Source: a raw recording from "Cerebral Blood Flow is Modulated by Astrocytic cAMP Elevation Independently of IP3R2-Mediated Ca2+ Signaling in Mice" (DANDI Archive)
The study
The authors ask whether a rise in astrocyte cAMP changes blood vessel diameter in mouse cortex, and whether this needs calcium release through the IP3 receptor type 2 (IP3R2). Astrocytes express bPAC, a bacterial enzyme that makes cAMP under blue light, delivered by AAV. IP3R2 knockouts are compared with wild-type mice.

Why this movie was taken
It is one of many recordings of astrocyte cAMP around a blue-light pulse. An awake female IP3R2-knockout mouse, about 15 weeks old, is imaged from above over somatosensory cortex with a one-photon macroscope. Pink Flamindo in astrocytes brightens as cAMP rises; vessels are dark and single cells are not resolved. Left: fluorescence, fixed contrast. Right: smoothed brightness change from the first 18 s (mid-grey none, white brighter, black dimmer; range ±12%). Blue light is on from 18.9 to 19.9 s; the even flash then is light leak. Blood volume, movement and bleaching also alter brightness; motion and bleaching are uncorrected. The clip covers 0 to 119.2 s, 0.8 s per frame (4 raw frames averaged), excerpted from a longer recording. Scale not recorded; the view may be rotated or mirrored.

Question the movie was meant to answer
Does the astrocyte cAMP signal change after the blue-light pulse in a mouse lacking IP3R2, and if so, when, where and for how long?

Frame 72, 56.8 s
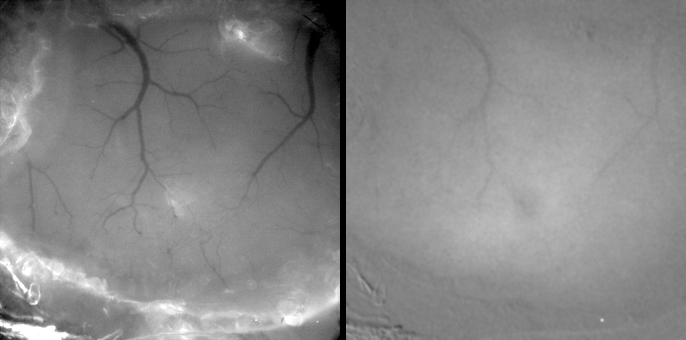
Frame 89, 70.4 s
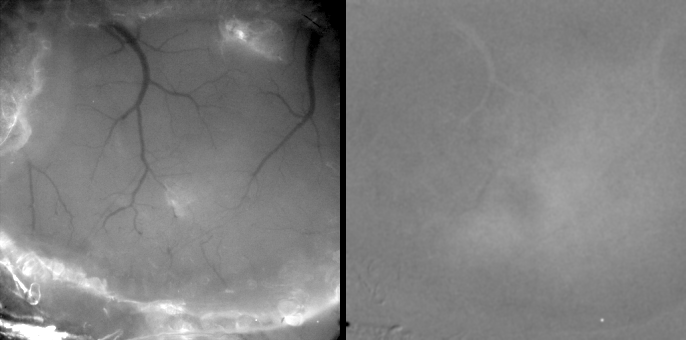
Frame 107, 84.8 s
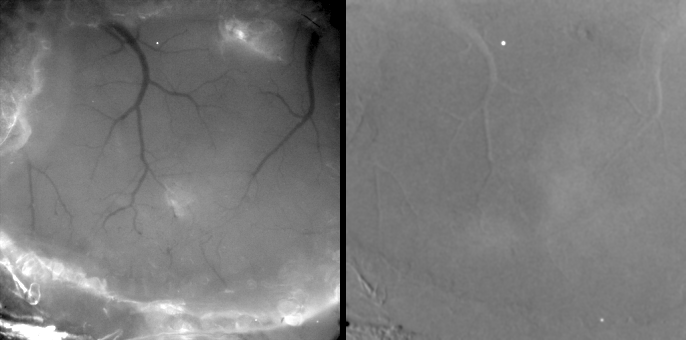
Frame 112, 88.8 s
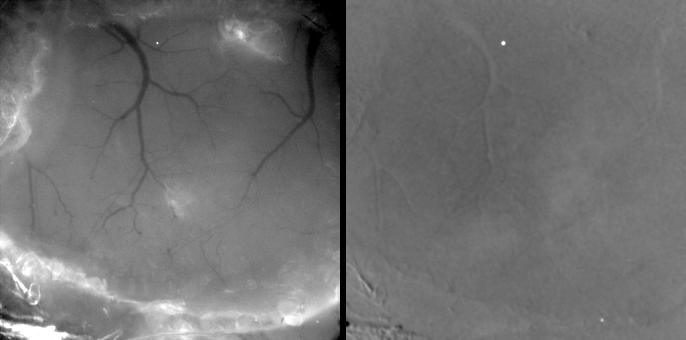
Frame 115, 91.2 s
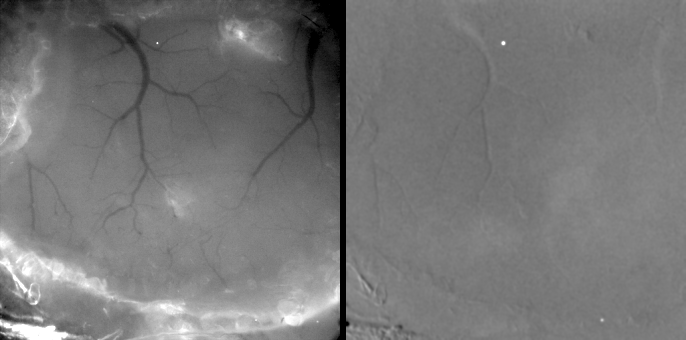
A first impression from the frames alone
The late remnant has an oblique edge between the two vessel territories. Seen: from about 68 to 98 s the weak remaining elevation lies on the second tree's side of an oblique border running from the inner patch toward the second tree. The larger tree's territory is already at or below baseline. The border stays in about the same place through several movement events. The early plateau was broad across both territories, with its peak near the patch and lower margin, so decay time differs between regions. Inference: the border could follow AAV spread, blue-light intensity, a vascular territory with a different blood volume, or a cortical region with different phosphodiesterase or adrenergic tone.

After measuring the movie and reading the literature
Light-triggered astrocyte signal fades unevenly across cortex
After a blue flash raised the messenger cAMP in a mouse's cortical astrocytes, the glow lasted about 14 seconds longer on one side of the view than the other, in the same place in both recordings of this mouse; why is not settled, and uneven light or gene delivery is the likeliest cause.

What cannot be settled comes first: light dose, viral expression, blood volume and cortical region were not varied or measured independently, so the cause of this border remains untested.

The border itself is real. A one-second blue pulse makes astrocytes carrying bPAC produce cAMP, and the field brightens at once. On the way down, the right side held 2.55% more dF/F than the left at 70-80 s, against 0.00±0.13% before the pulse. Half-decay was about 14 s later on the right in both recordings of this mouse, whose late maps match with r=0.99. Movement was sub-pixel, both sides shared the same rises and dips, and averaging or 8-bit storage could not create the difference. Some details were misread: the left reaches baseline only at about 76-78 s, a second lobe lies on the larger tree's side, part of the edge is a hole at the bright baseline patch, and the border is graded and creeps about 20 px. "Between vessel territories" is a description, not a mechanism: the residual does not follow a vessel.

I first favoured uneven blue light strongly. The leak, corrected for the cAMP rise, increases to the right, and light with plateau fits 89-91% of this mouse's late map. That fit proved non-specific. Position alone fits 81%, light adds at most 0.01 beyond plateau and position in all six recordings, two of four other mice's light maps work as well, and one half of the field often fails to predict the other. In the two other knockouts the fit reaches only 0.46 and 0.64. The edge is also sharper than predicted, and what is left over repeats (r=0.92).

One wider result emerged. At roughly equal plateau, the image's right half reached half-decay later in 6 of 6 recordings from 5 mice, both genotypes, by 2.4 to 11.2 s. A lamp set at a fixed angle would do this; so would heads mounted alike over cortex that clears cAMP unevenly. Whether the right falls more slowly or merely later is unclear: slower in 4 of 4 windows in the repeat, 1 of 4 in the main movie.

Uneven dose, by light or expression, remains likeliest (about 0.5), because longer light is known to prolong bPAC responses in cells (PMC5544736, PMC8522238). Regional clearance is a live rival (about 0.2-0.25); blood volume is less likely.

The source paper was not found, only its record. No opened paper maps regional fading of astrocyte cAMP. What is new is the repeatable unevenness and a caution: a field-average decay time mixes regions that fade at different times.

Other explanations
(a) Regional clearance of cAMP (phosphodiesterase, adrenergic tone, cortical area): 0.25. For: lag survives plateau matching; the same image side in 5 of 5 mice, if heads are oriented alike; repeatable fine edge; slower right fall in 4 of 4 windows of the repeat. Against: right slower in only 1 of 4 windows in the main movie; no area map; plateau matching does not match hidden cAMP. (b) Tissue optics or thinned-skull/injection-site structure setting the apparent border: 0.1 as main cause, likely a contributor. For: hole exactly at the bright baseline patch. Against: baseline brightness correlates weakly with the late map (r=0.24). (c) Blood volume by vascular territory: 0.1. For: left falls below baseline first; one wavelength, so haemoglobin could not be removed. Against: difference steady through shared events; residual does not follow vessels; a lobe lies in the larger tree's territory. (d) Motion, bleaching or display: 0.05. Against: sub-pixel shift, result from the undifferenced left panel, weak relation to the end map (r=0.33 main, -0.23 repeat), uncorrected late map gives similar fits (0.87 vs 0.89).

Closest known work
Nearest: PMC5544736 (passages opened): Pink Flamindo with bPAC in HeLa cells; amplitude and duration follow blue-light duration; dissociation constant 7.2 uM. Same tools and dose dependence; no cortical map. PMC8522238 (passages opened): bPAC and its membrane-anchored variant in neurons and oocytes; longer light gives larger, longer currents (variant). PMC6981284 (passages opened): Pink Flamindo in cortical astrocytes in vivo under noradrenaline; no regional decay in the passages read. PMC4945151 (passages opened): astrocyte processes respect barrel borders; anatomy only. PMC4140213 (abstract opening only): noradrenergic PKA across cortical regions, in neurons. Left as new: only that astrocyte cAMP fading is spatially uneven and repeatable across the cortical field; its cause is not shown.

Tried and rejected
My first draft rated dose at 0.7 because light plus plateau gave R2 0.89; the position, surrogate-map and held-out tests showed that this fit is not specific, and I lowered it. The claim that the right side falls more slowly (0.131 vs 0.173 %/s) depended on thresholds and failed 3 of 4 windows in the main movie. Raw leak vs late map r=0.92 was partly circular (leak contains the cAMP rise); 0.72 after subtracting the plateau, but only 0.38, 0.13, 0.75 and -0.27 in the other four mice. Light-matched left/right pixels: no overlapping range. Haemoglobin correction: one wavelength only. Genotype comparison: not attempted with 3 vs 2 mice. Excerpt and averaging: 0.8 s averaging, 8-bit depth and one fixed gamma cannot create a 2.5% left-right difference over thousands of pixels; no cortical pixel analysed was saturated in the leak frame. Ending at 119 s makes the end correction, and so the exact half-times, provisional.

